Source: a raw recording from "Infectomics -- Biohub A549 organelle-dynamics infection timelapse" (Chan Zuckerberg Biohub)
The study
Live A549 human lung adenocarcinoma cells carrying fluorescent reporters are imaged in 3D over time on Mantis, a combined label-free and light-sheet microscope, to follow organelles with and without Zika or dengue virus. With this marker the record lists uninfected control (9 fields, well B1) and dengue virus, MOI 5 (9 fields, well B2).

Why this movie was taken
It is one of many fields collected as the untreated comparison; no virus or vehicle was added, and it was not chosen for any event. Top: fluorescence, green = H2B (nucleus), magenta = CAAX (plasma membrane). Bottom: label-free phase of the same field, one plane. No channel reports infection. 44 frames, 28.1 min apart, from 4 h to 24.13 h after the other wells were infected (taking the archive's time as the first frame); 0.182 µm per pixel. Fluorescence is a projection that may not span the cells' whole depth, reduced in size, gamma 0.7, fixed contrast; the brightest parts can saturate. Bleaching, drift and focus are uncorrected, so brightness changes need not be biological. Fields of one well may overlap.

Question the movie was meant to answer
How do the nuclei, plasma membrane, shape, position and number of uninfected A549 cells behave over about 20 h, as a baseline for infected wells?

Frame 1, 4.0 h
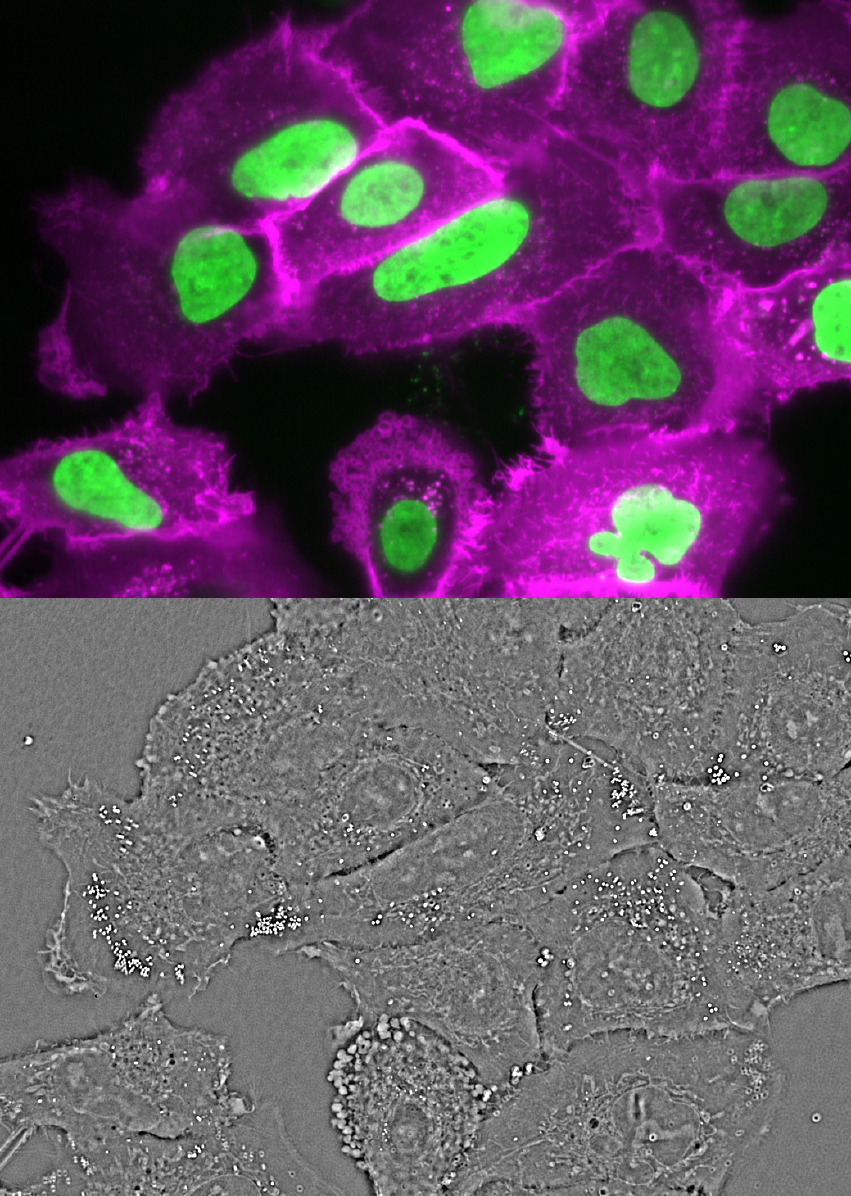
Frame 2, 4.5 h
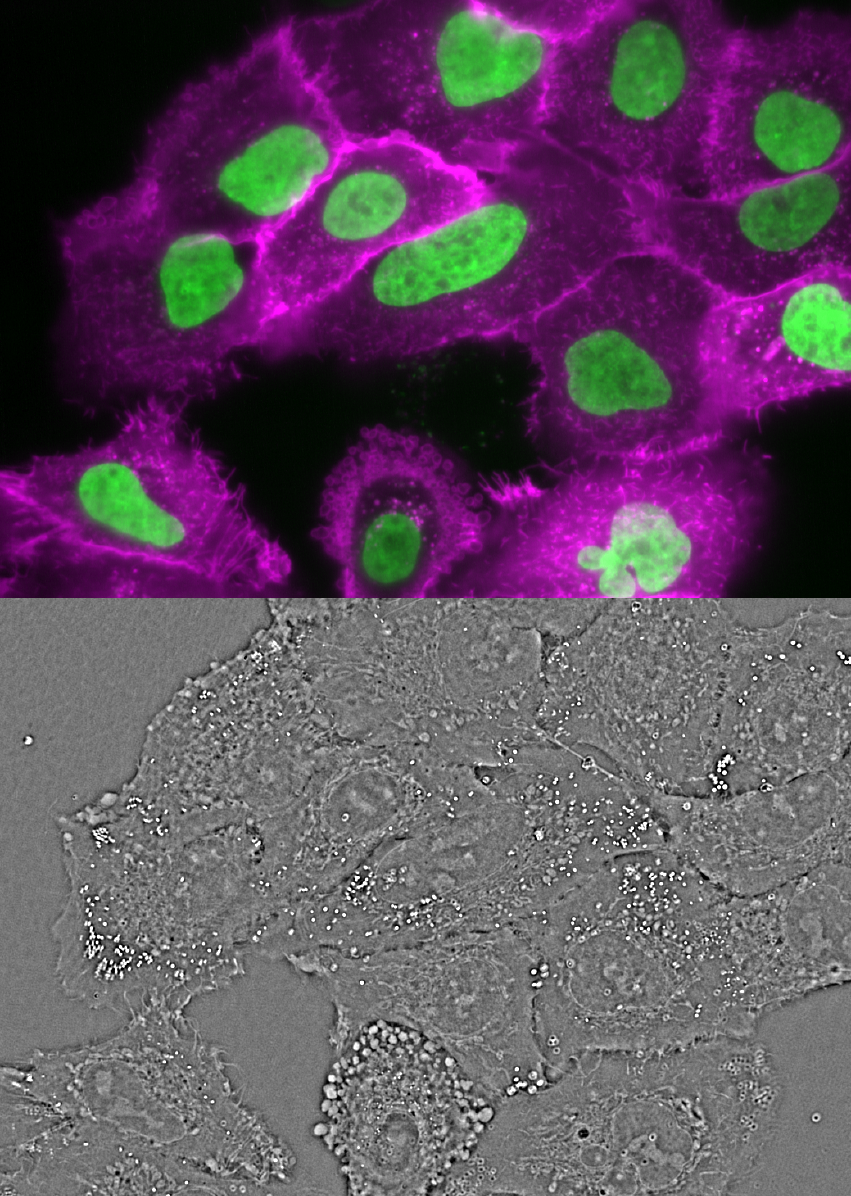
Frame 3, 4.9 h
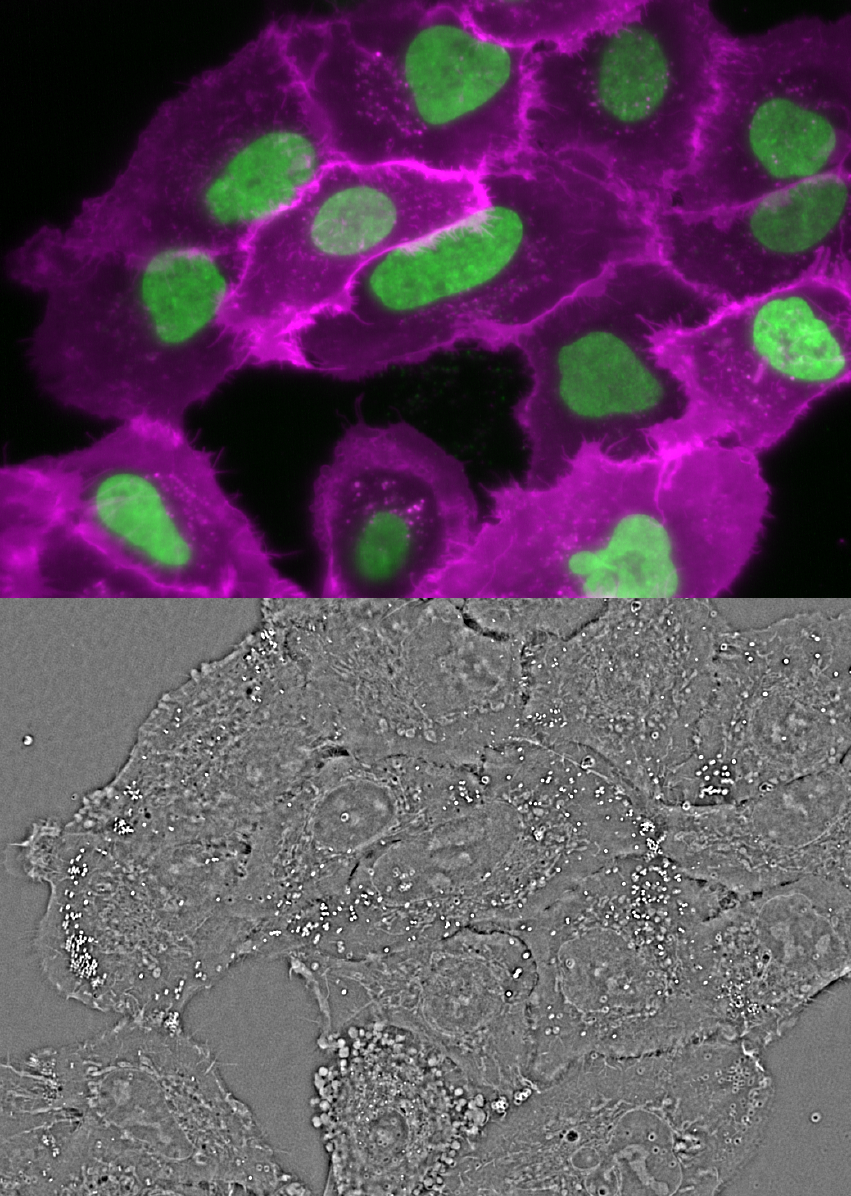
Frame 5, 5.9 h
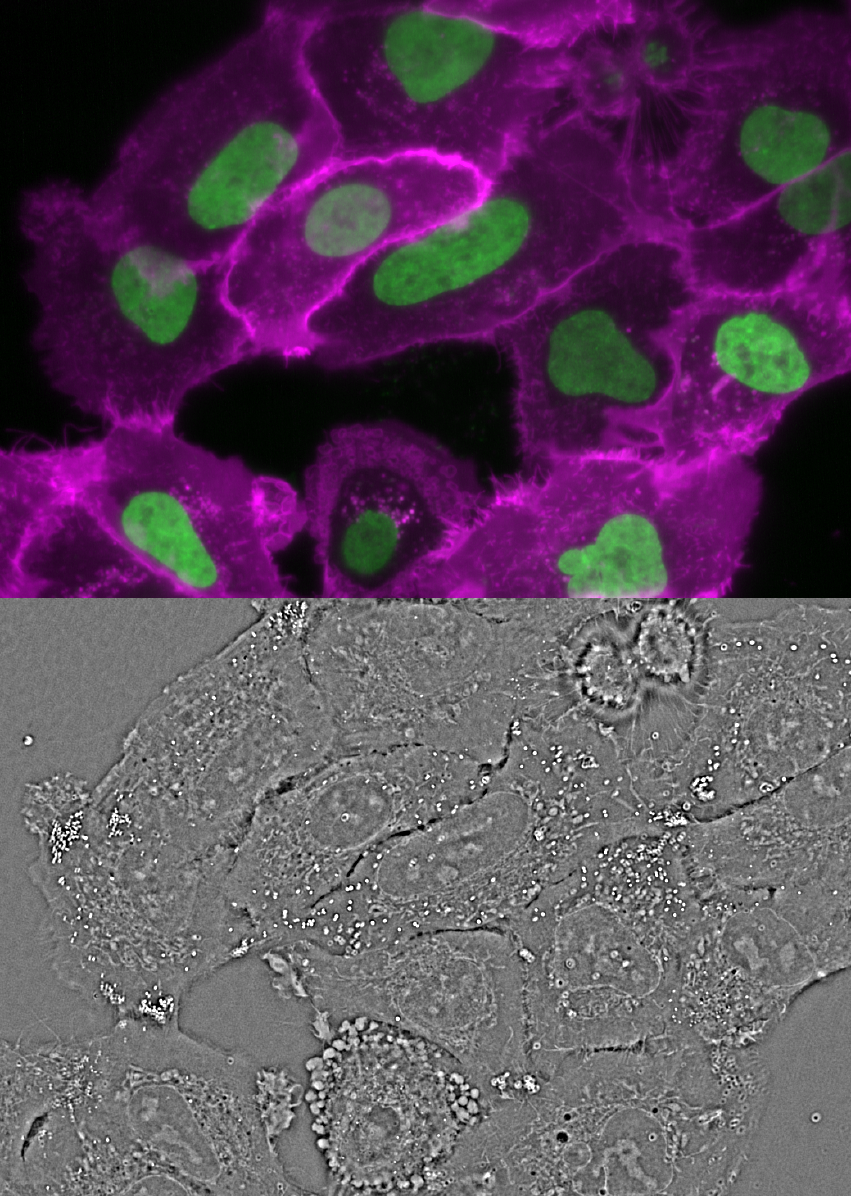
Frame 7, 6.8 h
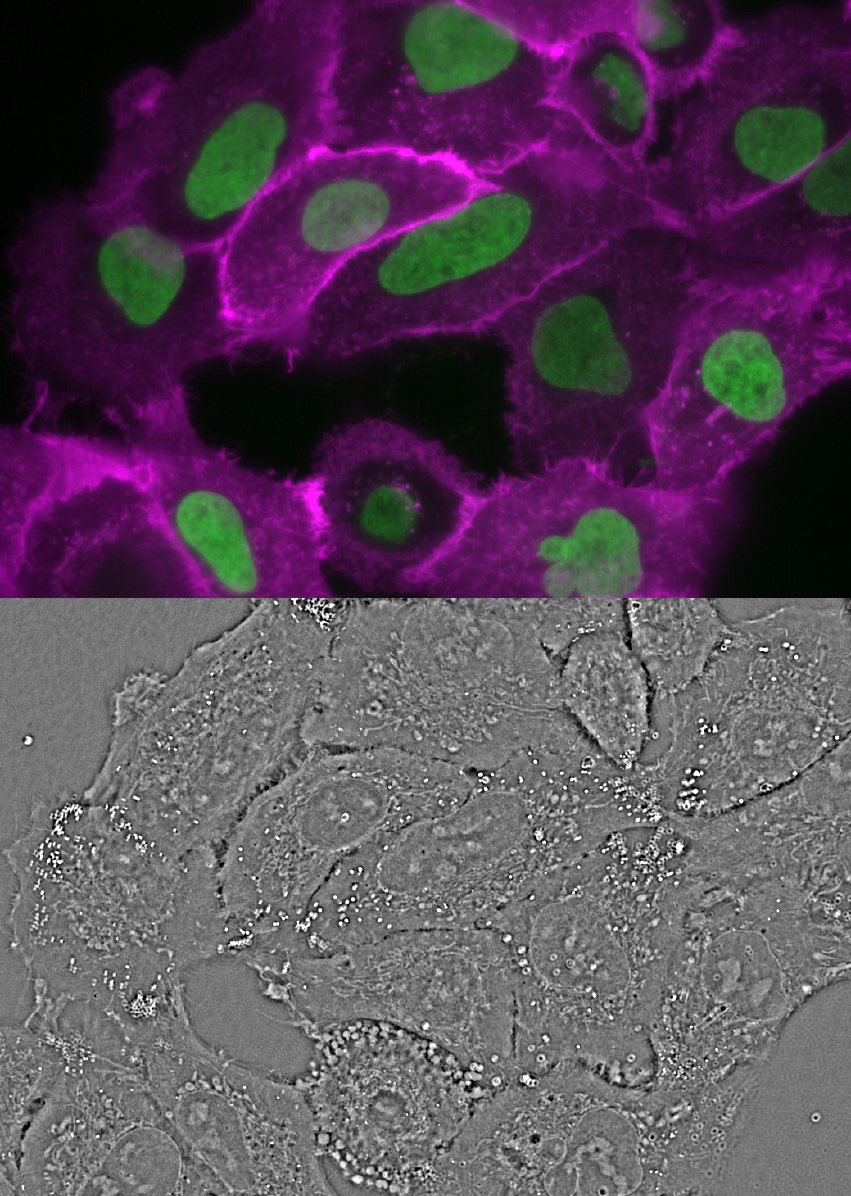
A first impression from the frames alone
Near-absence of both reporters is inherited by both daughters. Phase shows a spread, nucleolated cell that rounds, divides and makes two healthy-looking daughters. H2B and CAAX stay near bare-substrate level throughout, including after division. Bleaching cannot explain this, because the cell was already dark in the first frame beside bright neighbours. A stable, mitotically inherited loss of both reporters (silencing or transgene loss) is inferred. In an infection study such cells would be missing from any fluorescence-based count.

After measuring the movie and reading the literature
An unlabelled cell divides into unlabelled daughters
In a culture meant to carry fluorescent nucleus and membrane markers, one healthy cell with no detectable marker divided and both daughters stayed without detectable marker for about 11 hours; other such cells exist, and the movies cannot tell whether they lost the markers or never had them.

What the finding needs most could not be tested: no copy number, reactivation experiment, sorted cells or 3D stack is available. Cause is therefore open. What follows is one lineage, one division.

The dark gap in this field is mostly a cell. Phase shows a spread, nucleolated cell that rounds at frame 20 (12.9 h), is two at frame 21 and gives two flat daughters followed to the last frame. H2B contrast over the mother's nucleus is -0.28 in frame 1, where eleven labelled nuclei have 99.5-226.8, and -0.01 at mitosis. The daughters range from -0.44 to 0.80, when segmented labelled nuclei have at least 4.8. All 17 values lie within what discs placed away from nuclei give. After frame 1, CAAX over the cells is 0.09-0.67, close to bare substrate.

Limits. The test detects a dim cell early (8.21 in B1_001001, frame 1), but a dim cell of that group gives 0.75 at frame 22, no more than one daughter's 0.80. Thus the mother's early darkness is firm, whereas weak label in the daughters is not excluded. The display discards values below its black point and the projection may omit depth. Neither readily makes a cell dark while its neighbours are bright, and puncta inside it were recorded, but the black point could hide traces. Downsizing could not do this; every frame was inspected, so excerpting did not either.

Three of five other movies hold cells dark in both channels: two followed through B1_001000, two partial candidates in B1_002002 and one at the edge of a dengue field. Presence in both wells means infection is not required. Against a clean zero, one of the B1_001000 cells is slightly positive in 7 of 7 frames, and both read raised CAAX in frame 1. None of the five movies shows another dark cell dividing with followed daughters.

The observation is confirmed and the interpretation partly supported. 'Inherited' holds only in the plain sense that both daughters lack detectable label for about 11 h. 'Loss' is unsupported: the lineage was never seen labelled, and an untransduced cell would look the same. I favour a mixed stock. Whether both reporters share control is unresolved.

Heritable dark states of integrated reporters are known (PMC6795456; PMC4417590), so only this example is new. The practical point, by inference, is that H2B-based counts in fields like these can miss some living cells.

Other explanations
1. Silencing or copy loss specifically, about 0.4 together: no switch from labelled to dark was seen in the lineage, so 'loss' is untested.
2. Outside the projected depth, about 0.03: dark when flat, round and divided; puncta inside it are recorded. 3D stack, the decisive test, not available.
3. Bleaching, about 0.01 for the mother: dark at frame 1 beside nuclei of 99.5-226.8.
4. Trace label hidden by the black point or noise, about 0.1: the null's upper limit is about 1% of the labelled median at frame 1, and about 4-8% in frames 21-43. Not excluded, least of all in the daughters.
5. Bare substrate: rejected; phase shows nucleus, nucleoli, rounding and division.
6. Fluorophore fault in one reporter: unlikely, both are absent.

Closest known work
Nearest opened: PMC6795456 (passages), GFP-reporter proviral clones in Jurkat cells; each clone keeps a heritable on/off proportion over 8-9 days, while single cells flicker. Same: dark and bright cells in one engineered population, state largely passed on. Differs: HIV-1 provirus, sorted populations, known integrants; no filmed division in the passages read.
PMC4417590 (passages): lentiviral CMV-GFP silenced in haematopoietic progenitors with copy number about unchanged; mechanism tested, different cells. There TSA alone did not reverse silencing, so a failed HDAC test would not exclude it.
PMC9764128 (not opened): review of transgene silencing. PMC4234296 (not opened): GFP lost from a recombinant herpesvirus, an unreliable marker.
Left as new: only a filmed example in this A549 H2B/CAAX stock.

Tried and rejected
H2B-CAAX correlation: inconsistent, too few nuclei. The weak positive contrast in one daughter at frames 21-22 is within the null and 0.10 by frame 24; not taken as expression, but not disproved. The B2_002002 dark cell is rounded in frames 42-44, but the movie ends before any division, so it is not counted as a second case. A B2_000001 cell whose label fades is dim but labelled early; not counted. No frequency over 18 fields: five other movies is the limit, and a full nucleus count was not made.

